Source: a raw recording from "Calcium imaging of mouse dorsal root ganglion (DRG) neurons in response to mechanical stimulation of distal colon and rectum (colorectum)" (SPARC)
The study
The authors image calcium in mouse dorsal root ganglia (DRGs) still connected to the colorectum ex vivo, to characterise which sensory neurons respond to mechanical and chemical stimuli there and in which ganglia they lie.

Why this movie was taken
It is one of many recordings, across mice, spinal levels and stimuli, and was not chosen for what it shows. It films the L6 DRG of a 20.1-week female, zymosan group. VGLUT2 sensory neurons express GCaMP6f (brighter when calcium rises). The stimulus, read from the file name, is fluid flow along the colorectal lining (mucosal shear; 20-30 ml/min in the record); onset times are not recorded. Only a small share of a ganglion's neurons serve the colon. Widefield, 175 frames over about 35 s (timing inferred from this mouse's other recordings), one kept in 12, so brief events can be missed. Scale unknown. Top: fluorescence, reduced in size. Bottom: same field, aligned, each spot's rise over baseline relative to its surroundings (black none, white 4%), lightly smoothed; it hides field-wide changes, and movement, focus shifts or debris can light it up. Rings or crescents when tissue shifts are probably dust on the optics.

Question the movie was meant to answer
Do any neurons in this ganglion change calcium during mucosal shear, and if so which, where and when?

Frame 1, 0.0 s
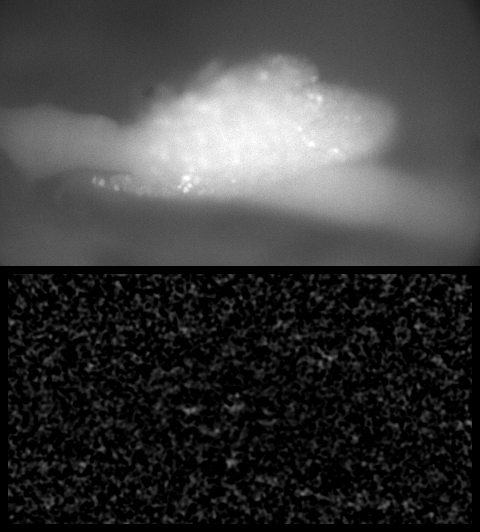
This L6 dorsal root ganglion holds the cell bodies of sensory neurons whose axons run out to the periphery, including the colorectum, and centrally toward the spinal cord. The ganglion forms the bright swelling, and paler fibre bundles leave it on both sides; the view alone does not show which is dorsal root and which is spinal nerve. VGLUT2 neurons, mostly glutamatergic afferents, carry GCaMP6f. In such neurons, flow that deforms the mucosa can open mechanosensitive channels in the endings; spikes then travel to the ganglion and can invade the soma, where voltage-gated channels admit calcium. A responding colonic afferent should therefore brighten as a single cell-sized spot, among many silent neighbours that serve skin, muscle or other viscera; colorectal neurons make up under a tenth of an L6 ganglion (PMC6513768). Prior zymosan could have sensitised these endings, but this movie has no control to test that.

At this moment nearly all of the ganglion appears at rest. Discrete bright somata lie along one margin beside the nerve and in the opposite half, but steady brightness may reflect high GCaMP6f expression, raised resting calcium in stressed cells, or autofluorescence, rather than firing. The rise-over-baseline map shows faint mottling, inside and outside the tissue alike. One small patch at the nerve-side margin stands out a little and may be a soma already above its baseline, though a single moment cannot show that. Whether flow has begun is unknown.

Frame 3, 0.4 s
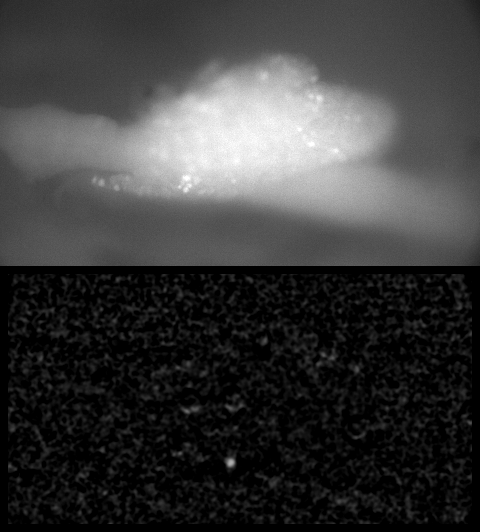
One neuron is raising its calcium. At the ganglion margin bordering the nerve, just beyond the cluster of bright somata, a faint patch in the rise-over-baseline map has strengthened over two successive steps into a compact, cell-sized spot. Its fluorescence, already about 2% above baseline at the start, nears 4% by 0.4 s. A build-up over a few tenths of a second fits spikes invading a soma, opening voltage-gated calcium channels and loading GCaMP6f.

The tissue lies still meanwhile, so a shift at the nearby ganglion edge does not explain the rise. No soma stands out there in the plain fluorescence view because out-of-focus light from the thick ganglion dilutes a change of a few percent. Because the cell was already active at the start and flow onset is unknown, it could be firing spontaneously, responding to flow, or serving another organ. The short, curved patches in mid-ganglion hold steady and look more like dust than cells. The other neurons show no clear change.

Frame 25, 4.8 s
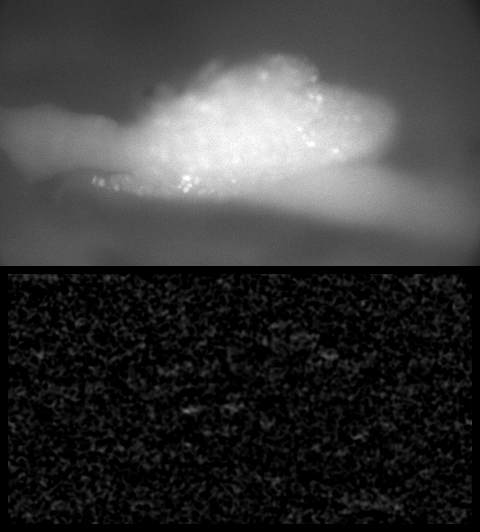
The neuron at the nerve-side margin has returned to baseline, completing a brief calcium transient. Its signal peaks at about 0.6 s at nearly 4%, falls to half by about 1.9 s and is mostly gone by 2.6 s, with a faint tail until about 4 s, all without moving. A quick rise followed by a fall over one to three seconds suits a short burst of spikes: once firing stops, channels close, and membrane pumps, exchangers, the endoplasmic reticulum and mitochondria probably clear the calcium while GCaMP6f unbinds. The tissue stays still throughout, so movement at the ganglion edge does not explain it.

The transient was already under way when the recording began and does not recur here. That stillness gives no sign that flow has started, so spontaneous firing is the simpler reading, although flow that does not tug the ganglion cannot be excluded. No other neuron shows a convincing rise. The curved mid-ganglion patches persist, unlike a calcium transient, and a diffuse glow at 3.4 to 4.0 s lies mostly outside the ganglion and has no compact core, so it is probably drifting material or a change in background light rather than neuronal activity.

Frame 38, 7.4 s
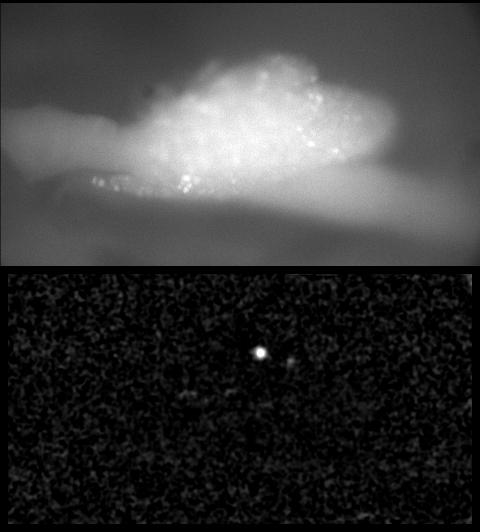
One neuron deep within the ganglion body, on the side away from the nerve-side margin, has begun a strong calcium rise. Its soma is indistinguishable from background at 6.6 s, a distinct round spot by 7.0 s, and above the map's 4% ceiling by 7.4 s, where its fluorescence reaches about 6%. Such a steep climb in one cell-sized spot suggests a train of spikes invading the soma, with each spike adding calcium before the last load is cleared. This is a larger and steeper rise than the margin neuron's.

The tissue, still until 6.4 s, first stirs slightly at 6.6 to 6.8 s, just before the neuron brightens, and shifts strongly only by 7.4 s, so the large shift cannot have produced the signal. The curved mid-ganglion patches instead move relative to the tissue, supporting dust rather than cells. A second, fainter spot beside the neuron, toward the bright somata, is emerging by 7.2 s and is still provisional.

The stirring probably marks flow starting to tug the preparation: in two other shear recordings of this ganglion the same neuron also rises within about 0.2 s of the first tissue movement. That makes a stimulus-locked response likely, although flow itself is not recorded.

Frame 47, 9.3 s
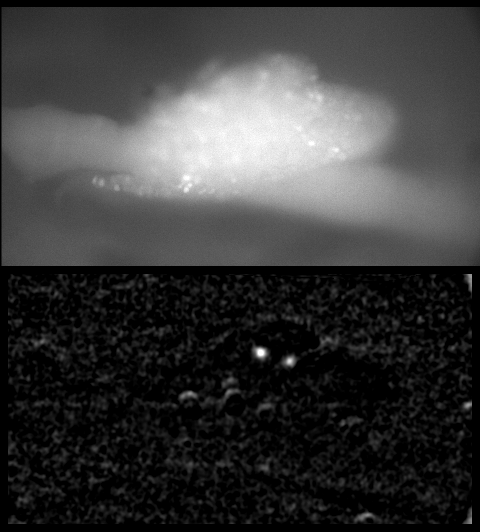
Two neurons now carry raised calcium, because the provisional second spot has proved to be a real transient. Its soma, between the first neuron and the bright somata, climbs gradually from about 7.2 s to about 8.6-8.9 s, then levels off. Both somata keep their places while the dust crescents fade and then return with a new tissue shift at 9.3 s, so movement does not explain them.

The first neuron stays above the map's ceiling, but it peaked at about 7.4 s and has since lost roughly a sixth of its rise. Calcium declining this slowly over two seconds suggests spiking that continues at a falling rate, though slow clearance from a large soma after a burst could contribute.

The second cell's later, slower rise may reflect a higher threshold or sparser firing. Near-synchronous onset in two neurons, just after the tissue first stirred, suggests a shared stimulus, plausibly shear, but cannot prove it without flow timing. No other neuron convincingly joins them, and the margin neuron stays quiet.

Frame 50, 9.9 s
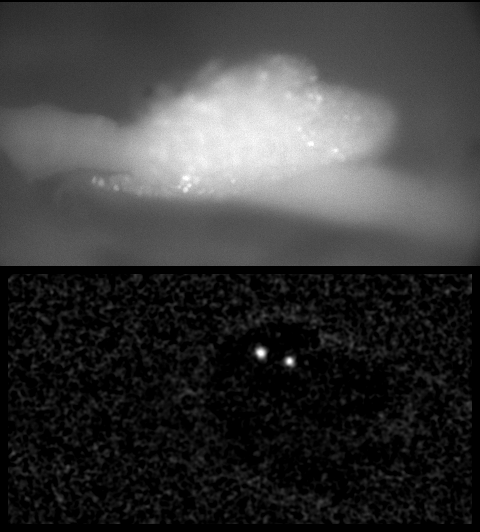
The two neurons are already moving in opposite directions: the second is still gaining a little calcium while the first is slowly losing it. The second soma looks much brighter by 9.7 to 9.9 s than at 9.3 s, but its fluorescence rises only by about a tenth, so its earlier levelling off was a slowing rather than a peak. This suggests that spikes still add calcium slightly faster than it is cleared. The first neuron remains above the map's ceiling, yet its rise is now about a quarter below its maximum, which fits firing that has slackened. Each cell therefore seems to follow its own firing pattern, even if one stimulus drives both.

The tissue moves back over the same interval and the dust crescents weaken greatly, so sharper alignment accounts for part of the second cell's apparent gain. Both somata nevertheless remain bright in the resettled tissue, which firmly separates their calcium signals from movement. No third neuron convincingly joins, so activity remains confined to this pair.

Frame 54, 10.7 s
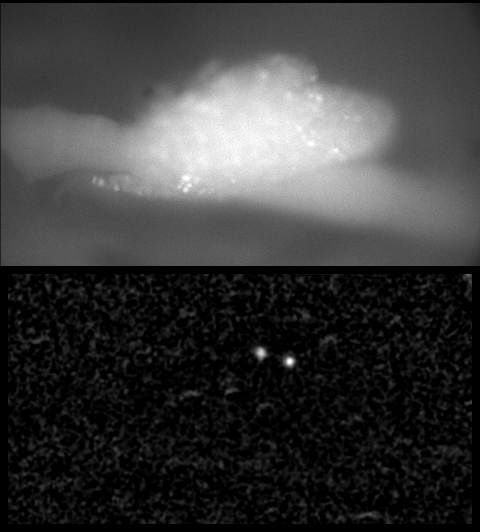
The two neurons are now diverging clearly: the first loses calcium faster while the second holds its load. The first soma, sinking slowly since about 8 s above the map's ceiling, drops by about a quarter between 10.3 and 10.7 s and so loses its saturated core. The second keeps a core at the ceiling with no real change. The first cell's firing has probably slowed further or stopped, so clearance outpaces entry, whereas the second probably still fires often enough to replace what it clears.

The first cell also began earlier, so a similar adapting response running slightly ahead could contribute, but the second shows no comparable decline, which favours afferents that adapt at different rates. The dust crescents begin to return at 10.7 s with a small tissue shift, which may exaggerate the last step, but the dimming started before it and spared the neighbouring soma. No other neuron joins.

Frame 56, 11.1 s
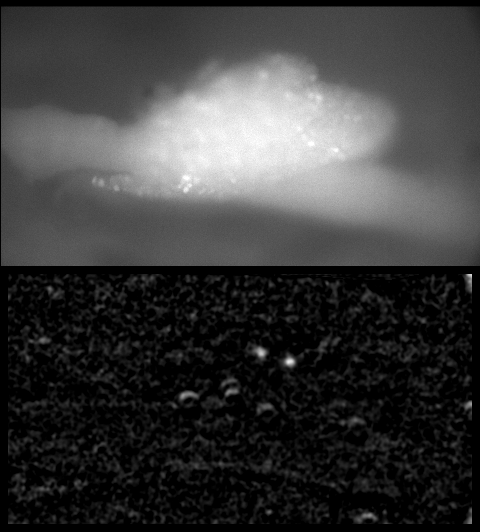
Both neurons still hold raised calcium, with the first now at about half its peak and the second on a plateau. The first soma declines only slightly between 10.7 and 11.1 s, so its faster drop just before has slowed; some spikes may still be reaching it. The second keeps its bright core at 10.9 s, and its core then looks a little dimmer and spread sideways at 11.1 s. Its fluorescence stays within the range of the previous second, so this is no clear sign that its firing has slackened.

The tissue is shifting further over these same steps, as the strengthening dust crescents show, and both somata lose their round outlines together, so imperfect alignment explains the second cell's small apparent drop well enough. The faint streak between it and the bright somata also appears with the shift and is too irregular to be a soma. No third neuron is recruited, and the movement has not evoked wider firing.

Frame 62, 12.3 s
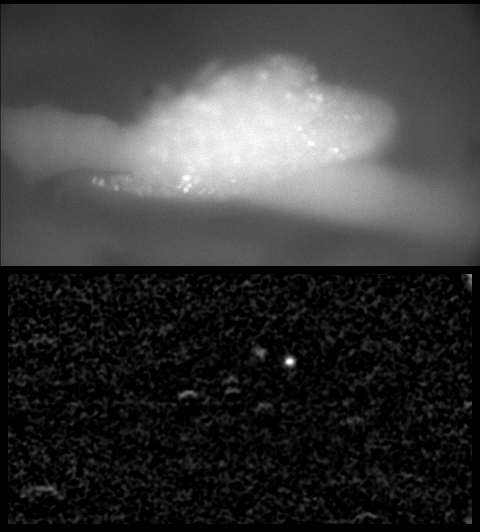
The two neurons have now clearly parted: the first is clearing its calcium while the second keeps its load. The first soma holds nearly level until about 11.7 s, then loses about a third of its remaining signal by 12.3 s, leaving a faint, ragged patch. A step down after a pause suggests that a low rate of spiking kept it up for a while and has now fallen again, so that extrusion, uptake into stores and GCaMP6f unbinding set the pace.

The second soma regains a round core at the map's ceiling as the tissue settles and the dust crescents weaken. Holding calcium there while its neighbour decays points to continued firing, although slower clearance could contribute.

If one stimulus drives both, the first cell probably adapts faster; separate inputs remain possible. No third neuron joins, and the streak near the bright somata has gone, as expected of a movement effect.

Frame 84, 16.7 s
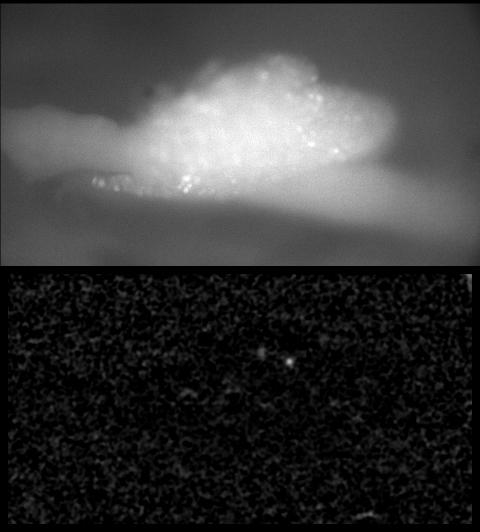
The second neuron has finally begun to lose calcium, after the first showed that it could still fire. The first soma, dim at about 12.5 s, brightens again to a peak near 13.3 to 13.5 s, at almost half its original rise, before fading by 14.5 s; weaker rises follow near 15.7 and 16.7 s. The tissue is nearly still around 13 s, so the main rebound is probably a further burst of spikes. Its firing therefore thins out in bursts rather than stopping outright.

The second soma stays at or near the map's ceiling through 13.7 s, dips by about a quarter near 14.1 s, recovers fully by 15.3 s, and only then falls, from about 16.3 s, to roughly half by 16.7 to 16.9 s. The dip and recovery suggest a brief slackening and renewal of spiking, which favours ongoing firing over slow clearance of one early load. Calcium held up for about eight seconds; in this kind of preparation, spikes at 8 Hz fuse into such a raised signal (PMC6513768).

The pair resembles a faster and a slower adapting afferent, but whether flow continued or stopped is unknown. No third neuron has joined.

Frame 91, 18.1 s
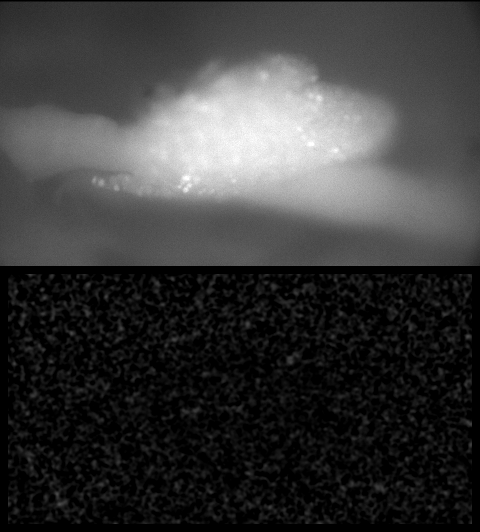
The second neuron is now clearing almost all of its calcium, bringing the paired response close to its end. Its soma is already at half by about 16.8 s, holds briefly as a compact spot near 17.3 s, is distinctly dimmer by 17.7 s and remains only as a faint, ragged patch at 18.1 s. Its spiking has probably become sparse and then stopped, so pumps, exchangers and internal stores now outpace entry.

The fall, begun at about 16.3 s, takes about two seconds, and the halt near 17.3 s suggests a few late spikes on the way down. Clearance this brisk makes slow removal an unlikely explanation for the long plateau and favours sustained firing that dwindled before ending. The tissue is still from about 17.3 s, so the last dimming is not a movement effect.

The first neuron brightens weakly again at 16.7 to 16.9 s, probably a few spikes although the tissue is resettling then, and keeps a trace of signal close to the mottling until about 18 s. No third neuron convincingly lights up. The near-silence could mean that flow ended or that both afferents adapted during continuing flow; without stimulus timing, these cannot be separated.

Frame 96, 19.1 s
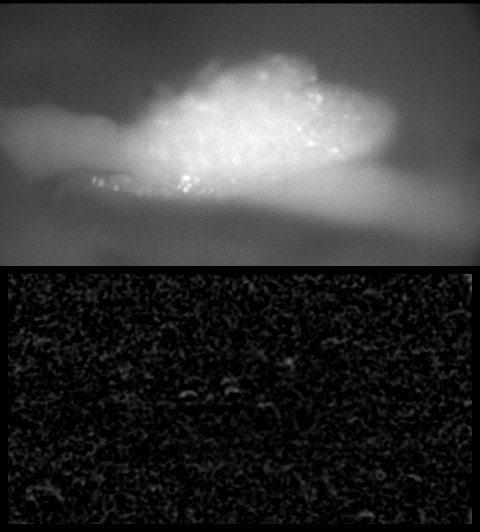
Both neurons of the pair may be reactivating weakly after falling nearly silent. By 18.3 s the second soma has sunk into the mottling, completing its clearance. A faint patch then appears at the first soma's site at 18.5 s and strengthens at 18.7 s, when the second soma also becomes visible again. By 19.1 s the first has faded, while the second persists as a dim, compact spot. Brief bursts of a few spikes could produce such small rises, a third or less of the earlier large responses.

The order is suggestive: the first cell again leads and drops out sooner, as in the large response, which would fit a renewed shared input or a flow pulse acting on a faster and a slower adapting afferent. The tissue, still for a second, steps slightly at 18.3 s, just before the first cell's rise, and shifts further as the dust crescents strengthen. That step could be the flow pulse itself, or it could merely disturb the alignment. Other neurons remain quiet, so any reactivation is confined to this pair and still provisional.

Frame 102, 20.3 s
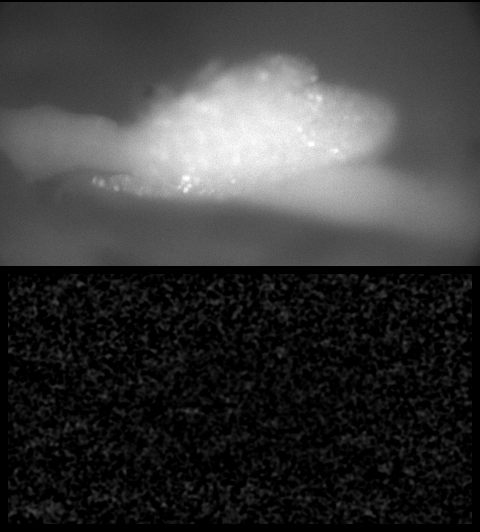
Both neurons of the pair are back at baseline, and the second neuron's weak reactivation looks more like a genuine small calcium transient than a movement effect. Its dim spot fades at 19.3 s and is lost in the mottling by about 19.5 s, while the dust crescents stay strong until 19.7 s and disappear only by 20.1 s. A signal produced by the tissue shift should have lasted as long as the shift did. A few spikes, adding a small calcium load that was cleared within about a second, would fit better, although a signal this close to noise remains provisional.

The first neuron does not brighten again. A faint patch near the second soma at 20.3 s is no stronger than the surrounding mottling, so it is not renewed firing. With the tissue resettled and no other neuron active, the ganglion is quiet; flow may have stopped, or the afferents may have adapted to it.

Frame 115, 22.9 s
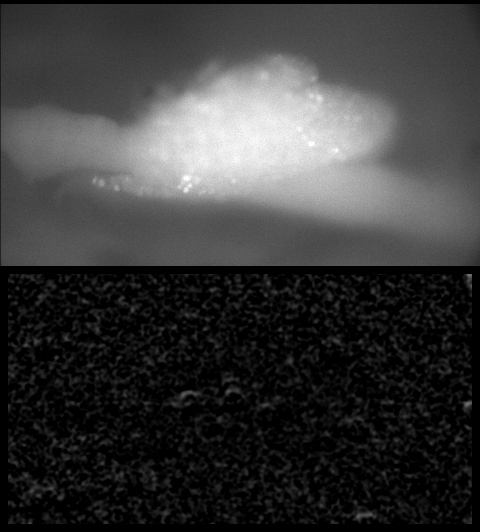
The second neuron has probably had another small calcium transient, and this time without its partner. A compact, dim spot appears at or very near its site, beside the bright somata, by 21.7 s at a little over 1%. It weakens from 22.1 s and sinks toward the mottling by about 22.7 s; a faint patch then returns at 22.9 s, perhaps the start of another small rise. A few spikes, admitting a little calcium that is then cleared, would fit this size and duration.

The spot appears as the tissue makes a first small step at about 21.7 s and fades while the shift and the dust crescents grow. Movement could therefore blur its onset but does not explain its decline. If the step reflects a flow pulse, only the second cell's endings seem to have answered it.

The first neuron shows no matching rise at 21.7 s, so a shared drive is less well supported here. The second cell may be firing sparsely after its large response, either spontaneously or because its endings are still weakly excited. The signal remains close to noise. The shift that follows recruits no other convincing neuron.

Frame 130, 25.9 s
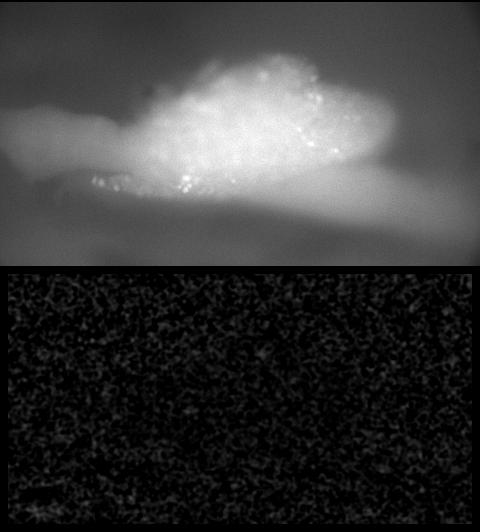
The pair of neurons flickers weakly, without any large response. The second neuron's patch at 22.9 s grows to a dim, compact spot at 23.1 s, fades by 23.5 s and returns faintly near 24.7 s; the first neuron shows a faint, ragged rise from about 23.3 to 24.4 s. Each reaches only about 1.5%, as a few spikes might produce, and each is provisional.

These flickers coincide with a tissue shift that is largest at about 23.5 to 24.4 s, when the dust crescents are strong, and that eases until the crescents nearly vanish by 25.9 s. Poorer alignment could contribute, but the two cells brighten at different moments while the shift rises and falls once. Movement on this scale produces nothing resembling the earlier large, round responses, at these or other somata, which supports reading those as real calcium entry.

Near 25.6 to 25.9 s, as the tissue resettles, a faint patch lies again at the first neuron's site. It barely exceeds the mottling. No other neuron is recruited. Weak, scattered firing would fit continuing low-level drive of the endings or spontaneous activity; ended flow would also leave the ganglion quiet.

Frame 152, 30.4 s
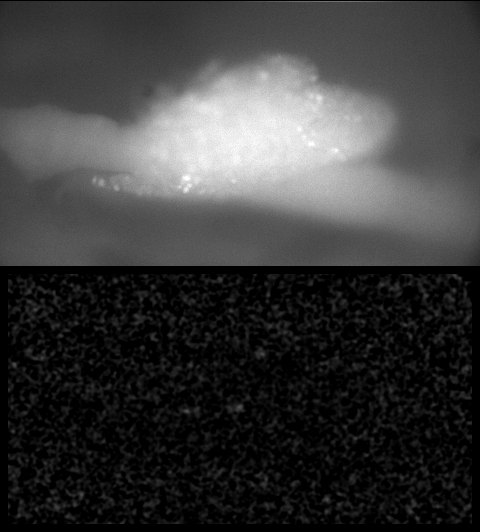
The first neuron has fired again strongly: a clear calcium transient rises and largely clears within about three seconds. Before it, both cells of the pair brighten weakly together at about 26.4 s, the second to about 2%, and fade by about 27.2 s although the tissue holds still, so this is probably a small burst in each. The first neuron's soma then strengthens from about 27.8 s, nears the map's ceiling at 29.0 s at about 4%, and is down to about a third at 30.4 s. A short burst of spikes would load the soma this way, with extrusion and uptake into stores taking over as firing stops. The early response was higher and much longer, so this burst probably contained fewer spikes.

The tissue makes only a small shift, at about 27.6 to 28.6 s, and the transient peaks after it has settled, so movement does not explain the rise.

The second neuron stays silent during this burst, which weakens the idea of one input always driving both cells. Spontaneous firing, or a flow fluctuation reaching only the first cell's endings, could do this. Whatever the cause, the first cell can still respond strongly, so its earlier quiet was not lasting exhaustion.

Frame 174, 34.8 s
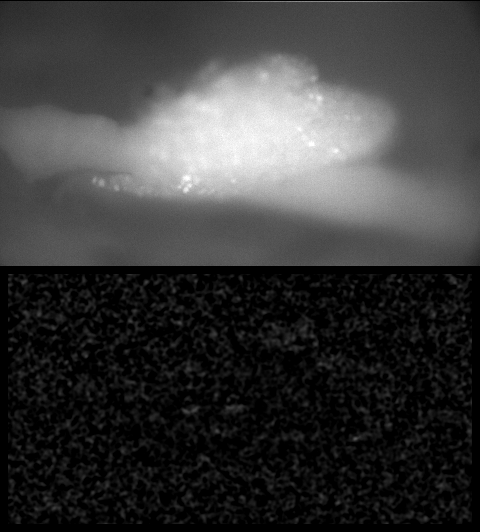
The first neuron has finished clearing its brief calcium load, and the ganglion is quiet. Its faint patch at 30.4 s is lost in the mottling by about 31.5 s and does not return, as expected if the burst stopped and extrusion and uptake restored resting calcium. The second neuron stays silent. The tissue, unsettled from 6.6 s until about 29 s, now lies still; that may mean flow has ended, though flow itself is not recorded.

A dim, broken glow develops over the upper lobe from about 33 s and persists at 34.8 s. It spans an area several somata wide without any compact core and amounts to a small fraction of one percent, so a slight focus or light change is likelier than recruitment of neurons, although weak out-of-focus activity remains possible. The dust crescents hold steady.

Across the movie so far, a margin neuron fired briefly at the start, before the tissue moved, and two neurons gave large responses from about 7 s, of which only the first fired strongly again, near 29 s. The pair are candidate shear-responsive afferents, because their rise follows the onset of tissue movement, but this movie alone establishes neither flow timing nor colonic origin.

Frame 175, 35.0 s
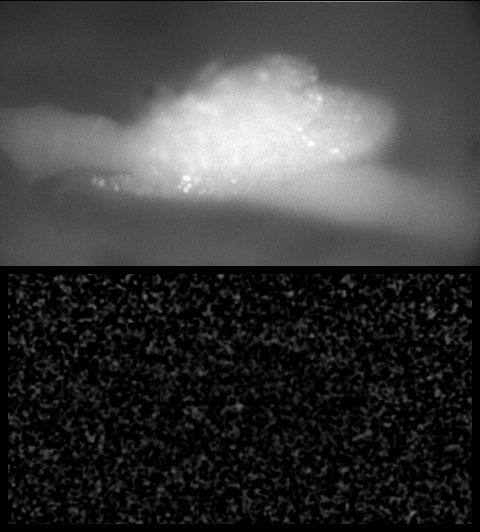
No neuron fires visibly in the last 0.2 s, and the ganglion ends the recording at rest. Both neurons of the pair stay at the level of the mottling, so the first cell's burst near 29 s remains the last convincing response.

The mottling is stronger at this step, on and off the tissue alike, much as it was in the first frame, because fewer neighbouring frames can be averaged at the ends of a recording. It is noise rather than widespread firing, and it could hide a very weak signal. The broad glow over the upper lobe can therefore no longer be judged, and its breaking up says nothing about whether it came from neurons; the tissue itself has not moved, and traces of the dust crescents remain. The quiet ending fits flow having stopped but cannot show it.

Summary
Sensory neurons in this L6 ganglion send axons to peripheral organs and to the spinal cord. Spikes started at an ending can invade the soma, open calcium channels and brighten GCaMP6f; pumps, exchangers and stores then clear the calcium. Most of the ganglion stayed silent. One neuron at the nerve-side margin gave a brief transient of nearly 4% (already under way at 0.0 s, peak 0.6 s, gone by about 4 s) while the tissue was still.

The tissue first stirred at 6.6 to 6.8 s. A neuron in the ganglion body rose steeply from about 7.0 s, peaked at about 7.4 s and then declined, reaching half near 12 s, with a rebound at 13.3 to 13.5 s. A second, nearer the bright somata, joined from about 7.2 s, climbed more slowly, held until about 16.3 s apart from a dip near 14.1 s, and fell to baseline by 18.3 s. Small, near-noise rises followed in one or both until the clearest, in both, at 26.4 s. The first fired strongly again, alone, from about 27.8 s, peaking near 29.0 s. The tissue lay still from about 29 s, and the ganglion ended quiet at 35.0 s.

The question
Three neurons clearly change calcium: one at the nerve-side margin at the start, and a pair in the half of the ganglion body away from it. Both of the pair are bright at 9.3 s; at 16.7 s the second is still visible while the first is faint; neither is active at 0.0 or 35.0 s. The first responds again around 29.0 s. Their compact shape, fixed position and independent time courses separate them from movement and dust.

Shear probably drove the pair. The first rose within about half a second of the first tissue movement, and in two other shear recordings of this ganglion the same neuron again rose with the first movement; the second followed it in one of them. Both also brightened at the tissue steps of two probable distension recordings, which supports a colorectal origin. Afferents answering both shear and distension are classed as muscular-mucosal (PMC6513768), a tentative label here. Flow itself was not recorded, so this is not proof. The margin neuron fired before the tissue moved and is probably not shear-driven. Failing to see others does not exclude weak, brief or out-of-focus responses.

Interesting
The pair starts within about half a second but falls to half about five seconds apart. The same order, with the first cell briefer, appears in another shear recording, so it is unlikely to be chance. It could reflect faster and slower adapting afferents, or different firing thresholds. I am confident of the difference, unsure of its cause. Repeated, timed flow steps with single-fibre recording would test it.

The near-synchronous onset might instead reflect coupling: in other work, colonic inflammation increases gap-junction coupling among the satellite glia around DRG neurons, and blocking it calms those neurons (PMC4602093). This is a weak guess, because the somata lie about three cell widths apart and later fire separately, and shared input explains the onset well. Gap-junction blockers, and stimulating one soma while imaging the other, would help.

The first neuron's solitary burst near 29 s comes as the tissue settles for good, and it also fired again late in one other shear recording. A response to flow slowing or ending, sensitised endings or spontaneous firing could cause it. The burst is clear; the cause is not. Recordings with a logged flow offset, long no-flow recordings in zymosan and control mice, and block of the peripheral nerve by lidocaine would locate the source.

